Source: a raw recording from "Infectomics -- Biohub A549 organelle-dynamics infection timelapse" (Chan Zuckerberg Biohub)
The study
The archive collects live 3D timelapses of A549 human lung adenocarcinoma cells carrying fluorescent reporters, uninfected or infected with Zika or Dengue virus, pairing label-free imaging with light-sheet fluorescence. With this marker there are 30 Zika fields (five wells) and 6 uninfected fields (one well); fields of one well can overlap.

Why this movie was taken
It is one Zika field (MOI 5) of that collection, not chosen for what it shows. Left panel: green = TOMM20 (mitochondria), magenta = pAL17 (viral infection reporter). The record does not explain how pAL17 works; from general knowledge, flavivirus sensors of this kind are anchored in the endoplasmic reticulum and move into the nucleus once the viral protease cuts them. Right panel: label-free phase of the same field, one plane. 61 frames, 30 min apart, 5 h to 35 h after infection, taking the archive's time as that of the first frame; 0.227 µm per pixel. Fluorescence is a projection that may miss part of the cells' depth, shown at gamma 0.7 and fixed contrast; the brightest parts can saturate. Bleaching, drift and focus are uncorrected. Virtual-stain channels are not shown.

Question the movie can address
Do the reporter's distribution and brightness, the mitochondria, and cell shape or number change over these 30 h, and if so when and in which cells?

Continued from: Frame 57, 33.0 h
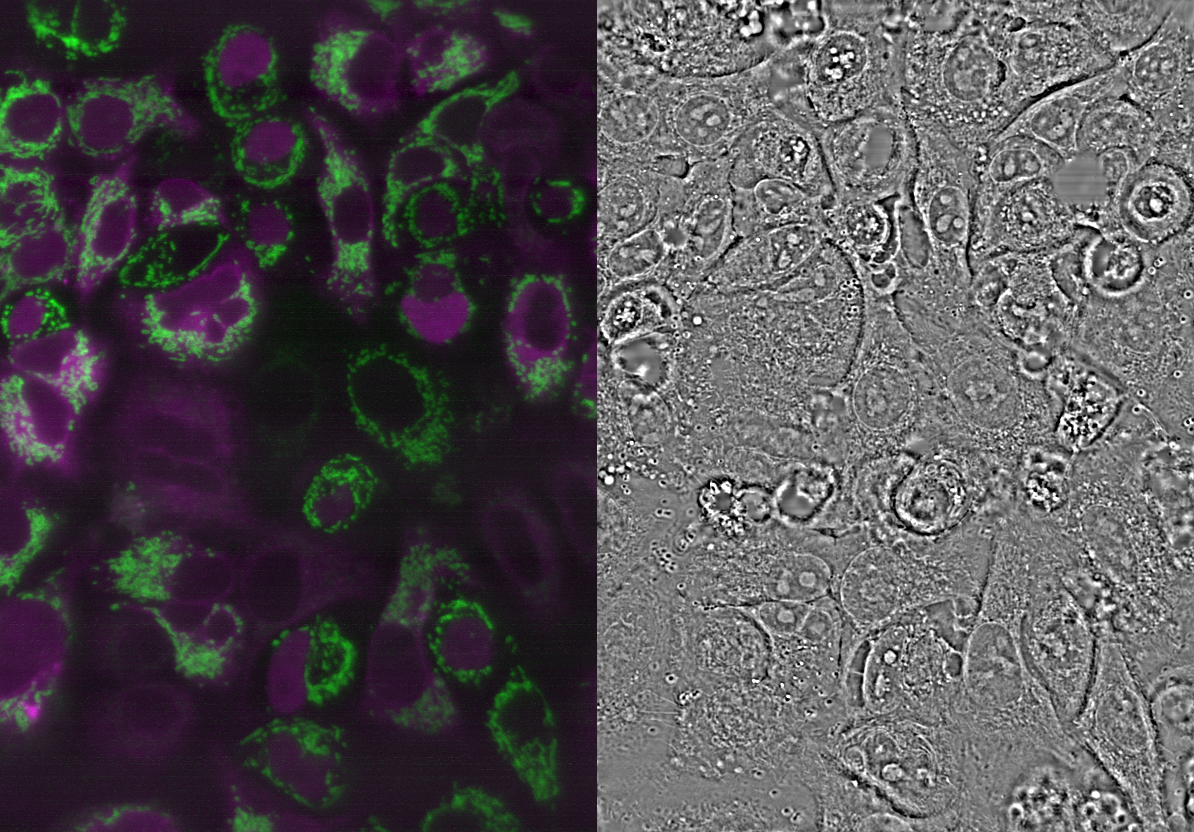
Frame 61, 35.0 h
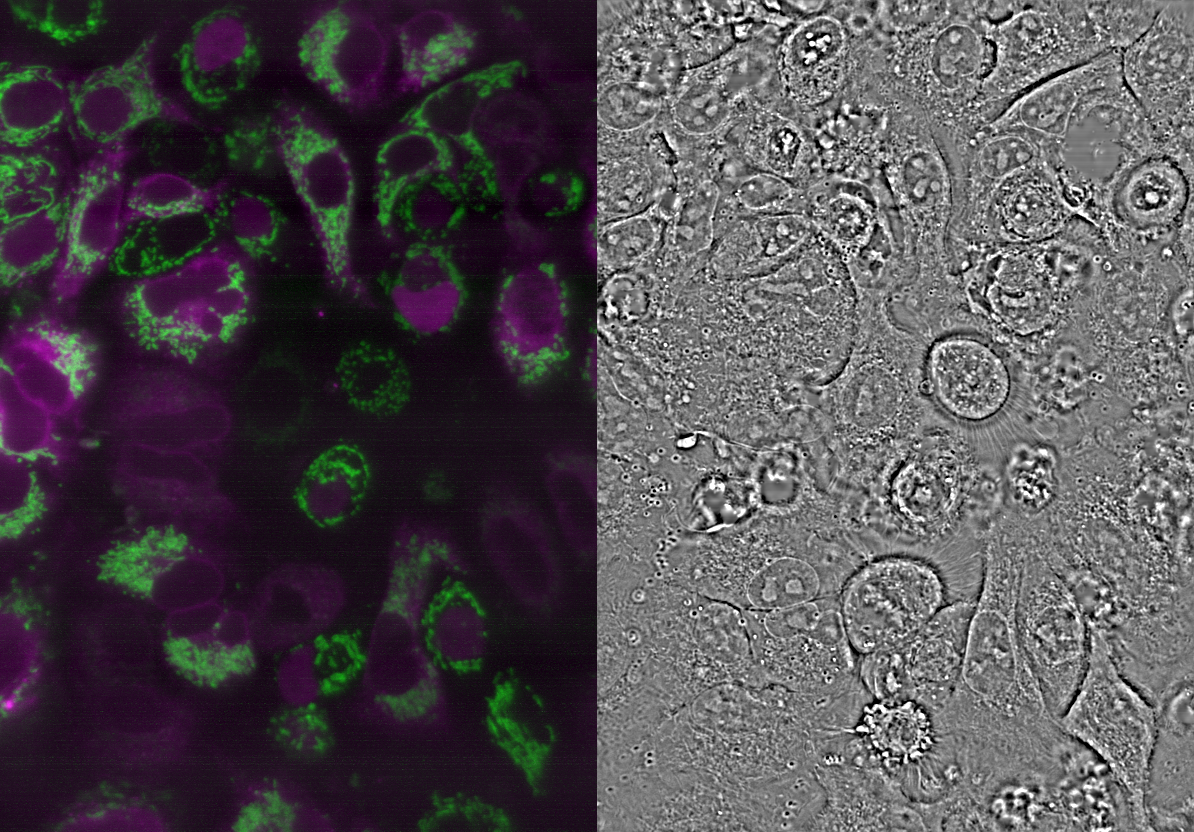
At the end of the movie, reporting cells are still dying while reporter-poor cells still enter mitosis. The surviving reporter-poor cell near the centre kept its mitochondrial ring until 34.5 h. By 35.0 h it is a smooth sphere on radiating retraction fibres with mitochondria scattered through it, so it is probably entering mitosis. A dim reporter below it has also rounded but keeps a nuclear outline, perhaps an earlier stage.

In the upper sheet, a strong reporter with ring-like mitochondria collapsed into blebs between 34.0 and 34.5 h. A small left-edge reporter shrank at 33.5 h and lost its signal by 34.0 h. Lower down, a weaker reporter became a blebbed sphere after 34.5 h, with TOMM20 compacted.

Over 30 h, nuclear pAL17 rose unevenly from about 12 h, with abrupt deaths later. Many survivors, including one with a lobed nucleus, keep short mitochondria or threads. In two uninfected fields the nuclei I could follow dimmed or stayed level, and late bleb clusters were rare in the frames sampled, so the virus is the likely driver; whether protease activity itself kills remains unproven.

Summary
These A549 cells form a motile, dividing sheet in which TOMM20 marks mitochondria and pAL17 probably reports viral protease by moving from ER to nucleus. At 5 h the reporter was uneven, perinuclear and punctate, with weak nuclear signal. Until about 12 h division dominated: cells rounded, dispersed their mitochondria, split and re-spread within one to two hours, and cells filled the lower gap. Nuclear pAL17 changes then were mostly explicable by envelope breakdown, reassembly or unmasking. From about 12 h some nuclei brightened gradually, although the field was dimming, and by 17–21 h many were strong while neighbours stayed dim. Most mitochondria remained threads or rods, shortening or becoming blobby in some reporting cells. A first death came at 15.5 h. Death became conspicuous from 20 h, when a reporter-poor cell burst beside a similar one that survived, and it took many strong reporters between 23 and 35 h. These usually stayed attached for hours, then collapsed within about an hour. Division continued in weak or reporter-poor cells; the central survivor was probably entering mitosis at 35 h.

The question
Largely answered, without full quantification. Nuclear pAL17 rose from about 12 h in a subset of cells: the nucleus below the blebbing pair gained about 40% between 12 and 15.5 h, and others rose until 21–25 h. Cytoplasmic puncta fell about tenfold in area between 5 and 20 h, against two- to threefold in two uninfected fields, where nuclei I followed dimmed or stayed level. A field from another Zika well also showed puncta loss, bright and indented nuclei, and deaths. In other cells a dengue protease sensor moves into nuclei from about 8 h (PMC9640912), so this order is plausible. Fluorescence dimmed throughout, so bleaching and altered synthesis limit brightness comparisons. Mitochondria changed modestly and unevenly, with rounder pieces and some rings, whereas uninfected cells mostly kept long threads to 35 h. Rounding came from division throughout, and increasingly from death after 20 h; late bleb clusters were rare in the uninfected frames sampled. Net cell number is unresolved. The virus is the likely cause of reporter change and death, but no independent marker shows which cells were infected.

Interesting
1. Mitochondria-filled hollows indented some nuclei, here and in another Zika well. In infected A549 cells replication vesicles and mitochondria gather on one side of the nucleus (PMC13288479), which might press on it. But the clearest example already looked two-lobed at 12 h, just after the cell had rounded, so failed cytokinesis may explain its shape. Confidence is high for deformation, low for cause. Test: lamin, double-stranded RNA and NS3 staining, with uninfected controls.

2. None of the divisions I could follow began in a cell with strong nuclear signal, yet a cell that divided by 17.5 h gave two reporting daughters, one among the brightest in the field; both died. Strong protease activity might block mitotic entry, but division does not protect a cell. Confidence is moderate for the pattern, low for a block. Test: lineage tracking with a cell-cycle reporter and endpoint viral antigen.

3. Collapse was abrupt after hours of strong nuclear signal, yet some strong reporters survived while weak and reporter-poor cells died. A late death threshold could vary between cells. Confidence is moderate for the timing, low for a threshold. Test: live caspase and membrane-integrity dyes, caspase or viral protease inhibitors, and survival curves aligned to reporter onset.

